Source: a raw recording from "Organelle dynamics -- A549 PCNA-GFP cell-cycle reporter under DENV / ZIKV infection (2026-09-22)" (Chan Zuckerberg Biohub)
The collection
Live A549 human lung adenocarcinoma cells, endogenously tagged with PCNA-GFP, were left uninfected (well C2) or infected with Dengue (C3) or Zika virus (C4) at MOI 5, with 28 fields filmed per condition. It was made to follow organelle and cell-cycle dynamics during infection. This is one field among many, not chosen for what it shows, and it may be uneventful.
What is filmed: Zika-infected cells, MOI 5, 70,000 cells seeded per well. Left panel: PCNA-GFP fluorescence (white), a reporter of DNA replication foci in S phase. Right panel: label-free phase of the same field, one plane. 91 frames, 30 min apart, from 3 h to 48 h after infection; virus was added before filming. 0.227 µm per pixel. Fluorescence is a projection that may not span the whole cell depth, reduced in size, shown at gamma 0.55 with fixed contrast; the brightest parts can saturate. Bleaching, drift and focus are not corrected. No channel shows which cells are infected. Fields of one well can overlap, so they are not independent replicates.

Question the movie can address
Do PCNA-GFP signal, cell division, cell shape and cell number change over the 45 h filmed, and if so when and in which cells?

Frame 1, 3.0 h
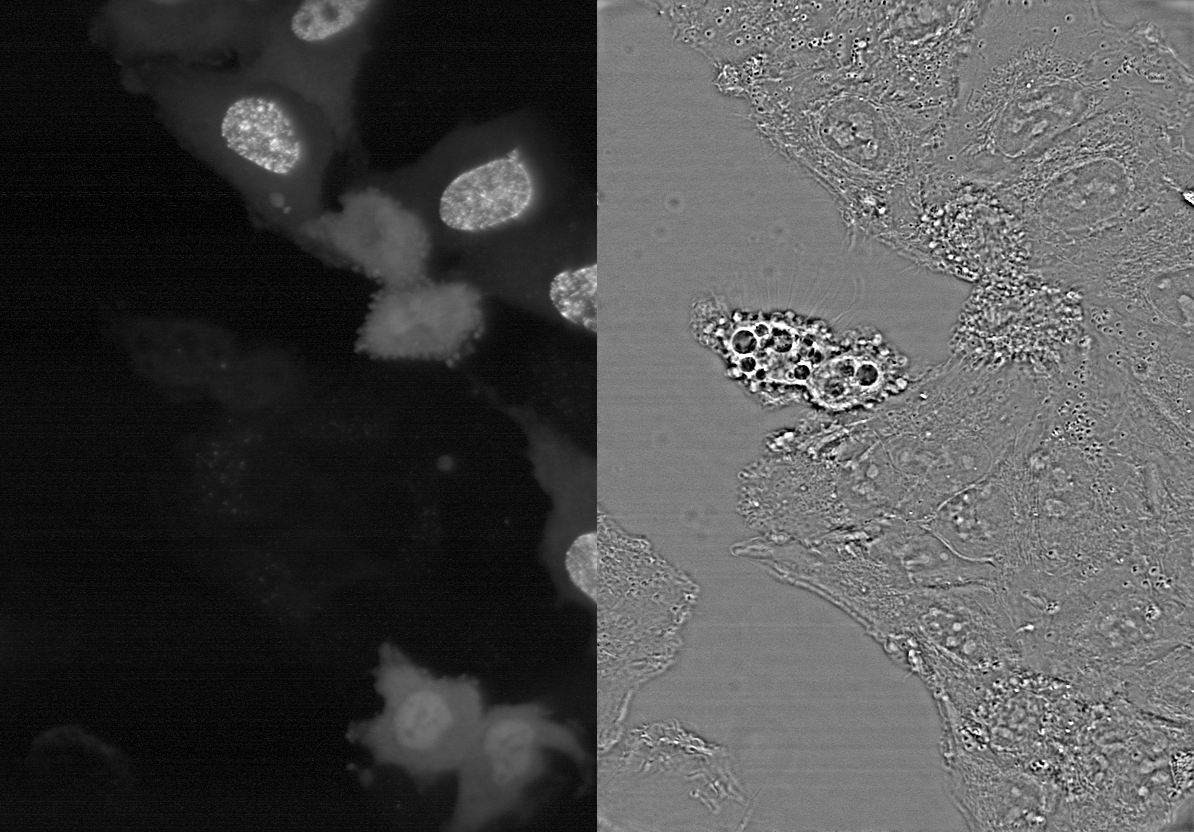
These are A549 lung carcinoma cells in a patchy monolayer bordering bare substrate, three hours after Zika virus was added. PCNA is the sliding clamp that holds DNA polymerases on the template: it gathers at replication sites in S phase, is mostly diffuse in the nucleus in G1 and G2, and spreads through the cell when the nuclear envelope breaks down in mitosis. The tagged protein therefore reports cell-cycle position, while phase shows shape, division and death. Zika replicates on cytoplasmic ER membranes, so the film asks whether infection disturbs the host cycle or survival.

Several cells are now replicating DNA, with PCNA packed into dense granular nuclear foci. Two adjoining compact, ruffled cells carry PCNA throughout with no nuclear enrichment, probably sisters finishing mitosis. Another neighbouring pair already has PCNA somewhat concentrated in the nuclei, as expected when early G1 daughters re-import it. Many cells visible in phase have almost no signal, so the tag probably reports on only part of the population.

One cell at the free edge is blebbed and full of large vacuoles, and looks severely stressed or dying. Zika causes vacuolation in other cells, but usually later, so this damage may predate infection.

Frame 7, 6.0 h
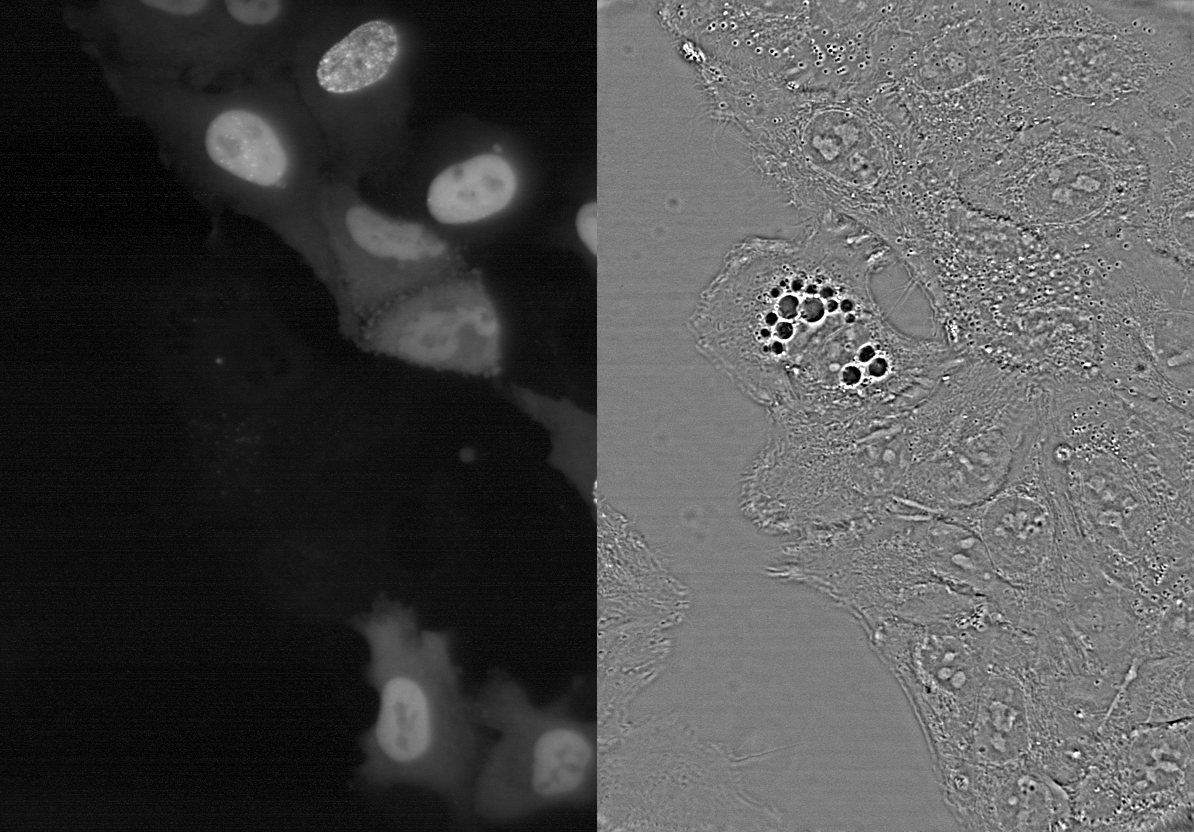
Three tagged cells finish copying most or all of their DNA over this interval. In two neighbouring nuclei PCNA shifts from dense fine granules to fewer, larger bright foci, the known pattern of late-replicating heterochromatin, then becomes mostly diffuse. One does so by 5.0 h but keeps a few small foci to 6.0 h, so its last replicons may still be open; the other still has several foci at 5.5 h and is fully diffuse by 6.0 h. A third, at the field margin, is diffuse by about 4.5 h. Clamps are probably being unloaded as the last replicons finish and the cells enter G2. Another nucleus still has foci, so the cells are not synchronised.

The two ruffled cells spread and gradually regain nuclear PCNA, one more clearly than the other, supporting the reading of sisters entering G1. The lower pair concentrates PCNA further.

The vacuolated cell was not dying, as I suggested: within 30 minutes it stopped blebbing and began spreading a lamella, though its vacuoles persist. Nothing here yet indicates a virus-induced S-phase block.

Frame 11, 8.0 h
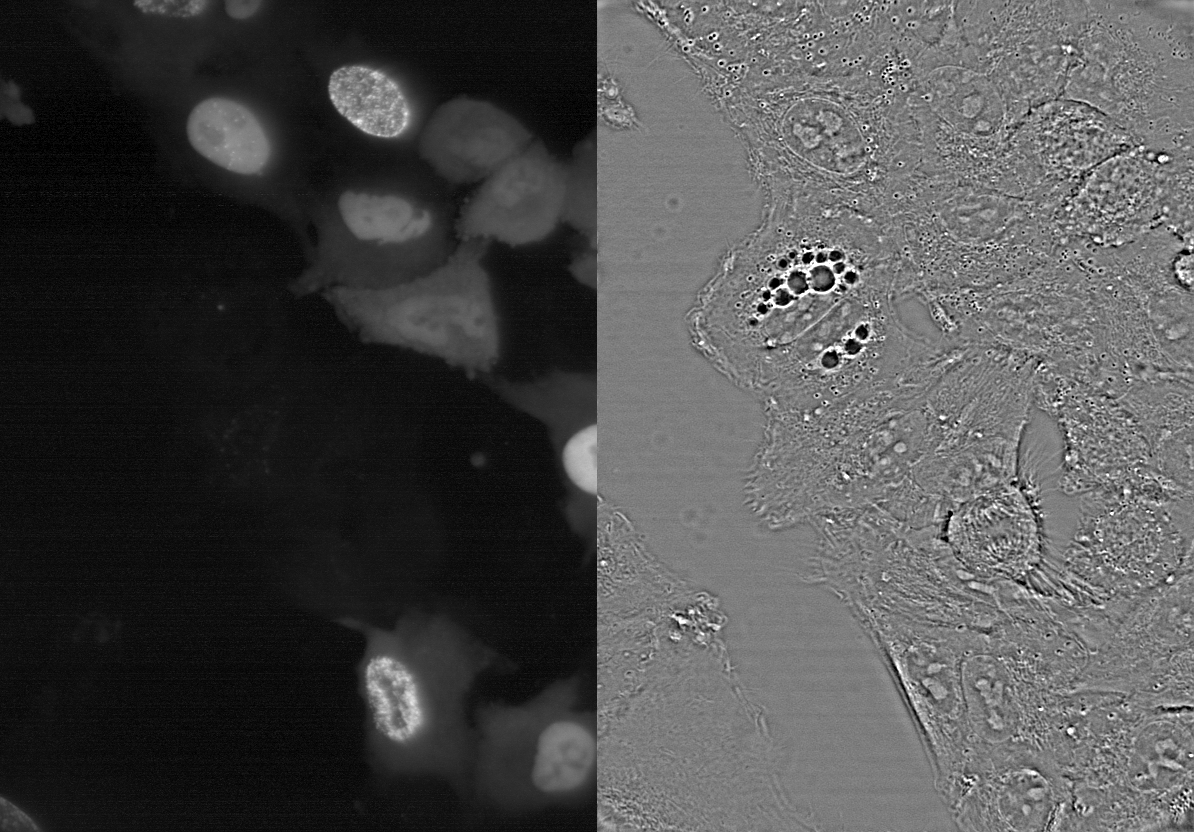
Zika-exposed cells are still dividing and starting new rounds of replication at 7-8 h. A tagged G2 nucleus loses its nucleolar shadows at 6.5 h as its cell pulls in, and by 7.0 h it has become two rounded daughters. PCNA fills both, as expected after nuclear envelope breakdown. They flatten by 8.0 h, and one shows slight nuclear re-enrichment. An untagged neighbour also yields a rounded pair at 7.0 h. A second untagged cell has drawn in on retraction fibres with no visible nuclear outline at 7.5 h, and granular, flattening cells occupy its place at 8.0 h, so it probably divided between frames. A third has rounded at 8.0 h after losing its nuclear outline at 7.5 h, probably entering mitosis.

One cell of the lower pair enters S phase: its diffuse PCNA becomes granular at 7.0 h and forms strong foci by 7.5 h as clamps are loaded. Its presumed sister stays diffuse, so either their G1 lengths differ or they were not sisters. A nucleus at the upper margin also gains foci.

The nucleus that had lost most of its foci by 5.0 h still shows a few small ones, so its replication may be ending slowly. There is still no sign of a field-wide cycle block.

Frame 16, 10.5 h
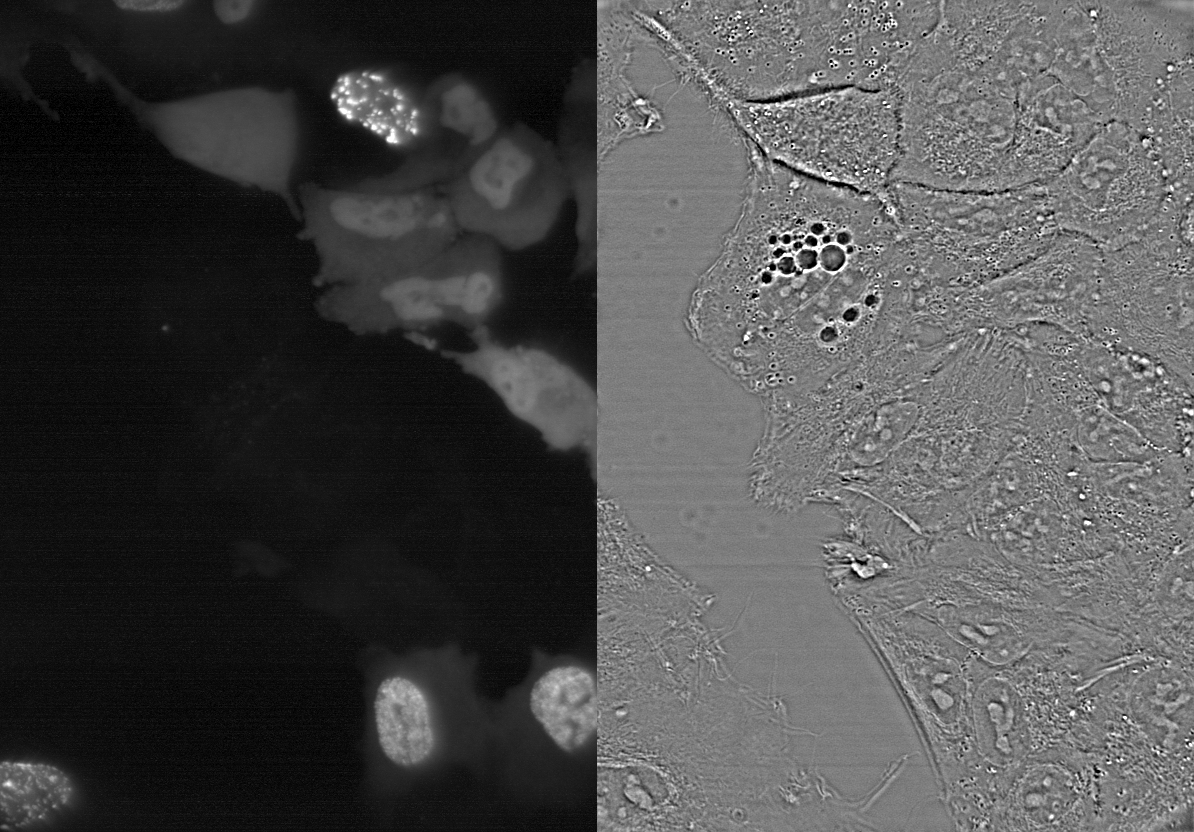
Zika-exposed cells keep entering mitosis and starting DNA replication at 8-10.5 h. The bright nucleus at the monolayer's lateral margin is intact at 8.5 h, but at 9.0 h its cell is compact and blebbing with PCNA throughout. It respreads by 9.5 h, so probably it passed through mitosis and is a daughter whose sister lies out of view. Near the free edge, another diffuse nucleus, probably G2, breaks down between 10.0 and 10.5 h as PCNA floods its contracting cell. The untagged cell that rounded at 8.0 h is replaced at 8.5 h by a broad, granular, bleb-studded sheet, as in freshly divided cells, so it probably divided between frames.

The late starter of the lower pair loads PCNA into foci by 9.0 h, about 1.5-2 h after its partner, so it was delayed rather than arrested, and both now show finer granules. In the upper S-phase nucleus, foci become fewer and brighter, as in late replication. The daughters born at 7.0 h steadily re-import PCNA.

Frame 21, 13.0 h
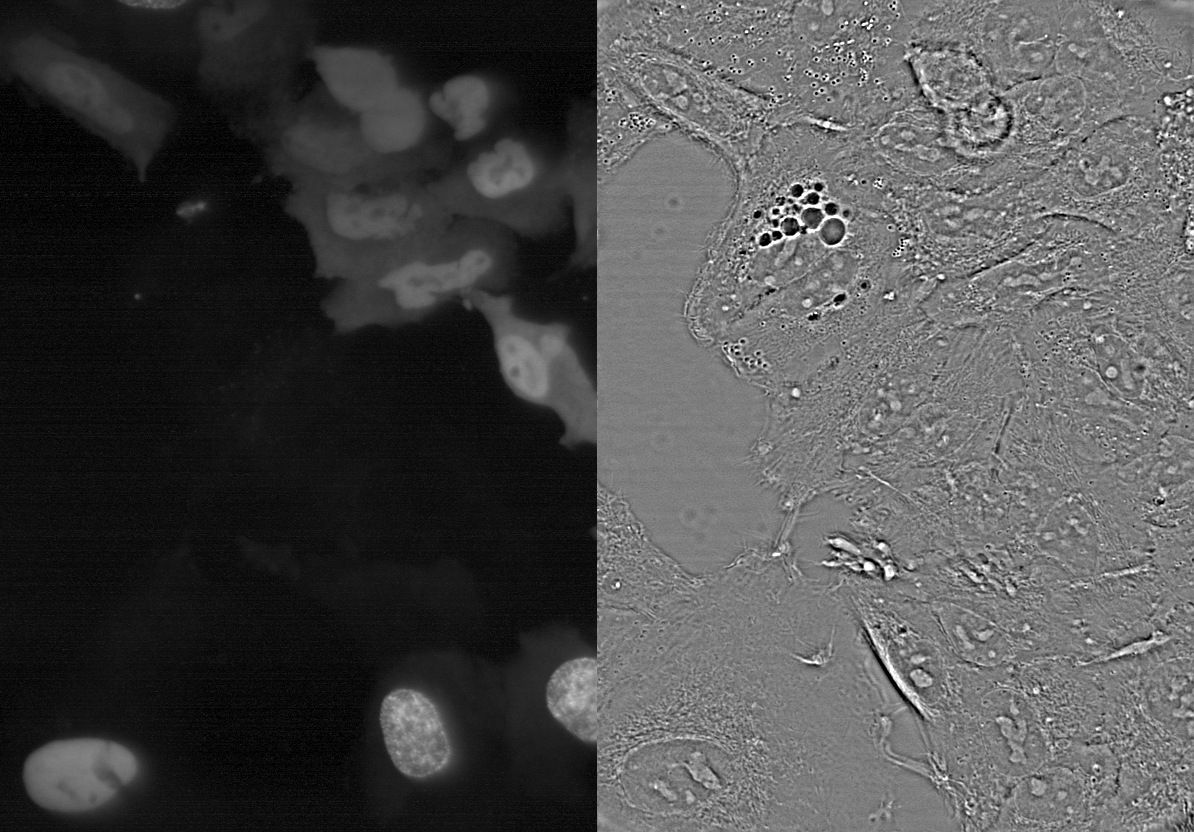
Two tagged cells and an untagged one divide in this interval, so Zika-exposed cells are still completing S phase, G2 and mitosis at 13 h. The contracting cell near the free edge is in anaphase at 11.0 h: two parallel bars exclude PCNA, as expected of separating chromosomes. This confirms its mitotic entry. It becomes two blebbing daughters by 11.5 h; they respread, and one visibly re-imports PCNA by 12.5 h. Below the vacuolated cell, an untagged cell contracts on fibres without a nuclear outline at 11.0 h and is two separated cells rimmed with blebs at 11.5 h; both are flat by 12.0 h, so such blebs are a normal part of spreading after division here.

The upper late-S nucleus loses its foci between 10.5 and 11.0 h, so its remaining clamps are released quickly. Its nucleus is still intact at 12.0 h, but by 12.5 h the cell is round with a plate-like PCNA-free bar, probably metaphase, and by 13.0 h it has formed two daughters. Its G2 therefore lasted two hours at most, which argues against a G2 block in this cell.

The lower-margin nucleus clears its last foci by 12.0 h, while the lower pair continues replicating. The vacuolated cell survives.

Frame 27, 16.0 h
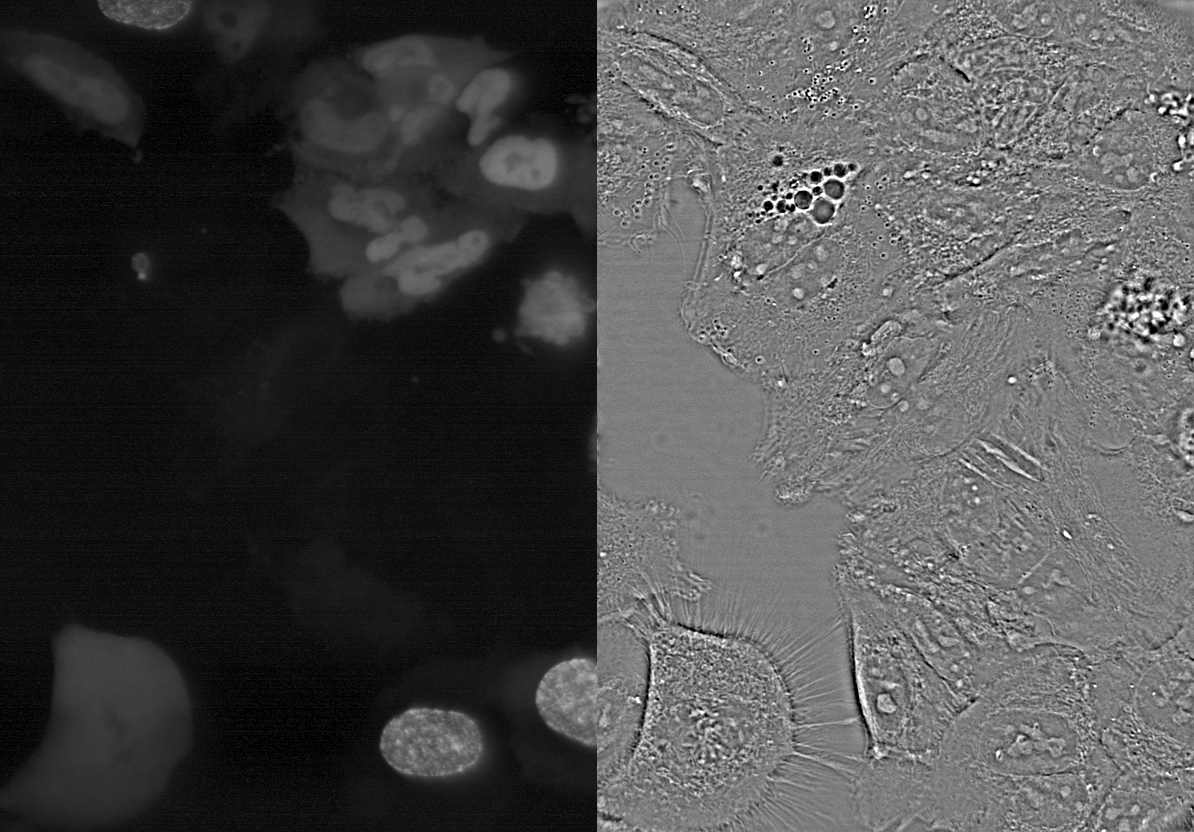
Zika-exposed cells now show both continued cycling and the first clear deaths. A tagged interphase cell at the lateral side of the monolayer, with PCNA still enriched in its nucleus at 14.5 h, begins blebbing by 15.0 h and is a shrunken cluster of vesicles by 15.5-16.0 h, with PCNA no longer confined to a nucleus. It is the daughter that respread at 9.5 h, so it dies in G1 about 6 h after mitosis. This fast collapse suggests apoptosis. A neighbour at the field edge also forms blebs from about 14.5 h. Infection could be the cause, although other work on infected A549 cells finds Zika apoptosis nearer 48 h (PMC8835863), and uninfected cultures also lose cells; no marker identifies infected ones.

The large lower-margin nucleus that cleared its foci by 12.0 h remains intact until 15.5 h. By 16.0 h its envelope has broken down, diluting PCNA through a cell retracting on long fibres, so it enters mitosis after roughly 3.5-4 h of G2.

The daughters born at 13.0 h flatten and begin re-importing PCNA. The lower pair still carries replication foci, at least 7-8 h after S-phase entry. The vacuolated cell survives.

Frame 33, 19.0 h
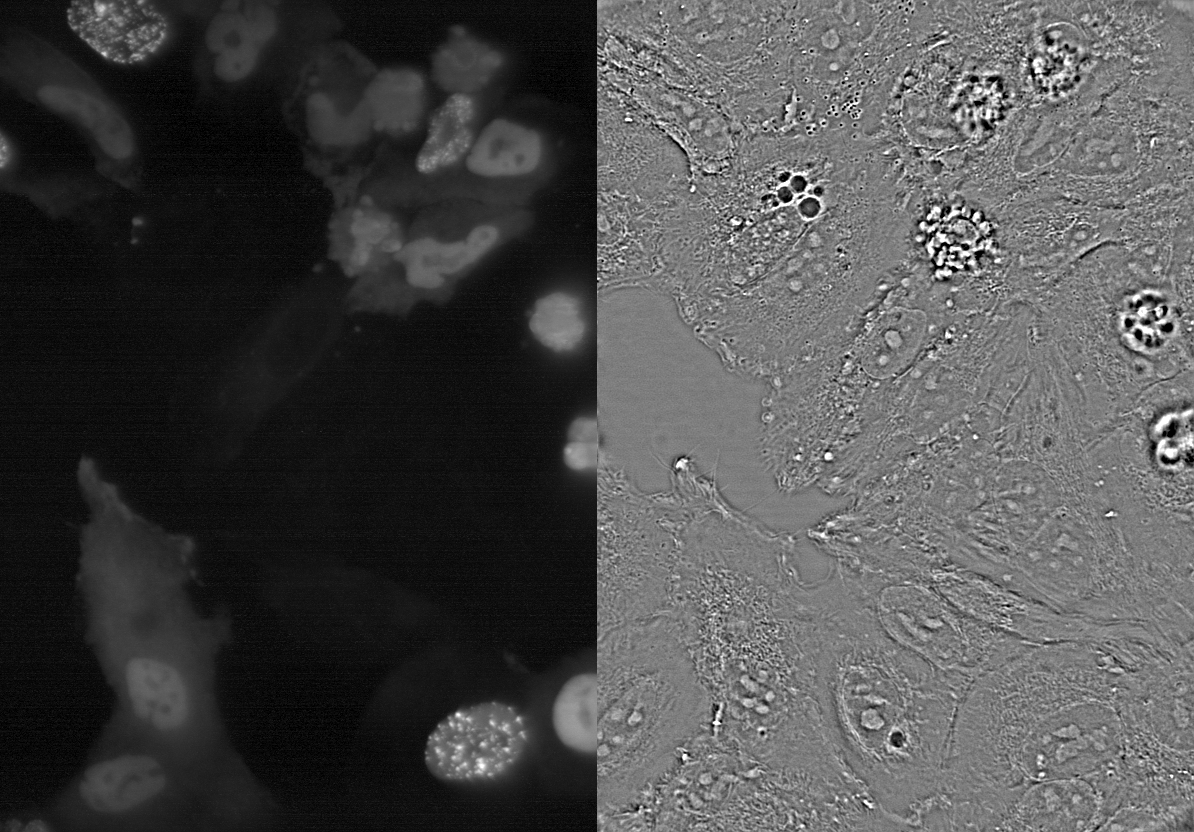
Death is spreading within the tagged cluster while cells elsewhere still complete S phase and mitosis. On the cluster's upper side, one of the two daughters born at 13.0 h blebs by 17.5 h and the other by 18.0 h, and both are separate shrunken bodies by 19.0 h, so both apparently die about 5 h after mitosis. A cell on the lower side, one of the ruffled pair seen at 3 h, has a nucleus drawn out into several lobes by 17-18 h and collapses by 18.5 h. Sustained blebbing without respreading suggests apoptosis, as does the first dead cell's compact remnant. Neighbours dying in succession fits infection or shared stress; the movie cannot separate them.

The lower-margin cell has divided: two blebbing daughters at 16.5 h respread by 17.0 h and re-import PCNA by 17.5 h, so its mitosis was fast.

The lower pair moves into late S. One nucleus drops from many foci to a few at 18.5 h and is diffuse by 19.0 h, while its neighbour still has coarse foci. S phase here therefore lasts roughly 10 h or more. One daughter of the 7.0 h mitosis, now with a lobed nucleus, has gained foci by 19.0 h, after about 12 h in G1; its sister beside it has not. Replication therefore continues beside dying cells.

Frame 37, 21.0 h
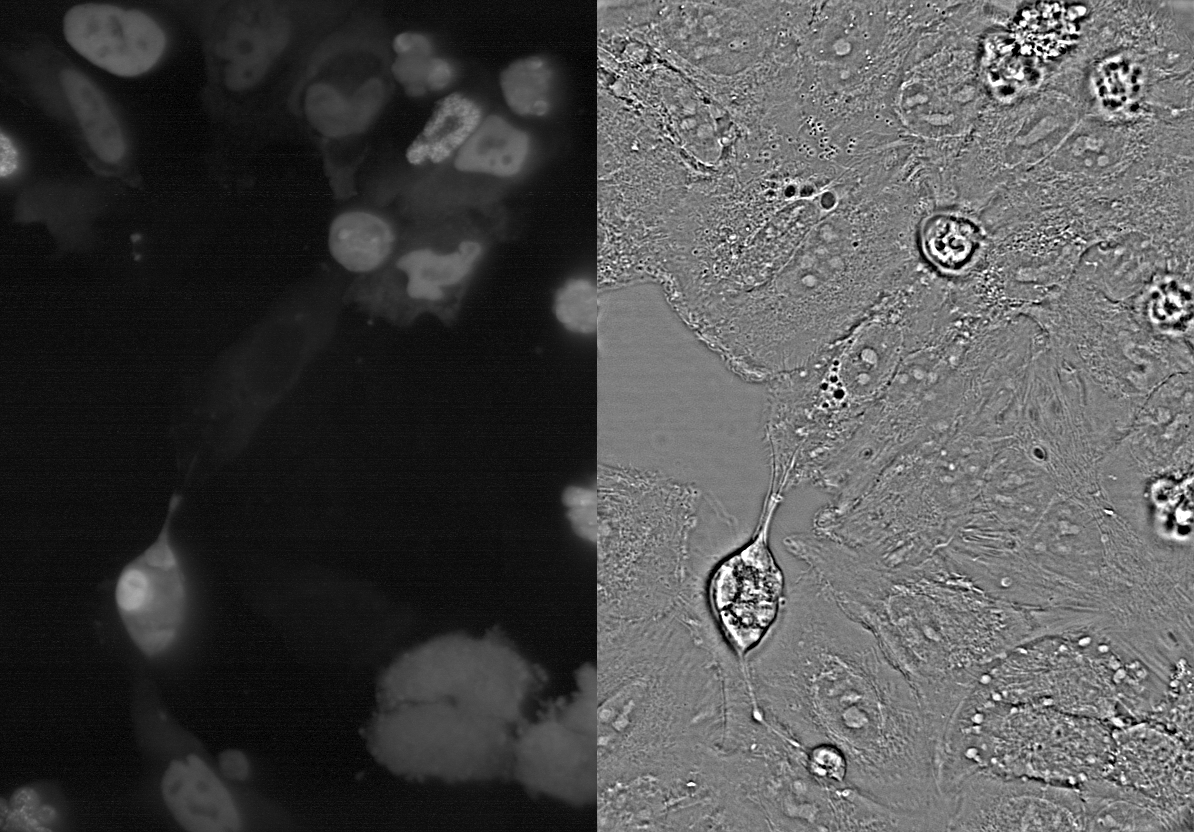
Zika-exposed cells finish S phase and divide while another cell collapses nearby. In the lower pair, the nucleus with coarse foci releases its clamps between 19.0 and 19.5 h and is still intact at 20.0 h. By 20.5 h both partners are round with PCNA throughout, and by 21.0 h the fully visible one has made two flattening, blebbing daughters. Its G2 lasted 1.5 h at most, and the near-simultaneous mitosis supports their being sisters. The upper-margin nucleus goes from fewer, larger foci to diffuse PCNA by 20.5 h.

The spread cell at the free edge, one of the daughters formed at 16.5 h, retracts and blebs by 19.5 h. Its nucleus has shrunk to a compact, PCNA-bright ball by 20.0 h, and the cell becomes a smooth spindle held by tethers. Only 3 h after its last mitosis and without an S phase it cannot be dividing again, so this is probably apoptosis in early G1. Its sister stays spread with an intact nucleus.

The collapsed cell on the cluster's lower side stops blebbing and rounds up by 20.0 h without respreading, as late dying cells often do. One cluster nucleus is bent into a crescent; Zika replication vesicles cluster on one side of the nucleus in A549 cells (PMC13288479) and might press on it, but infection is unproven here.

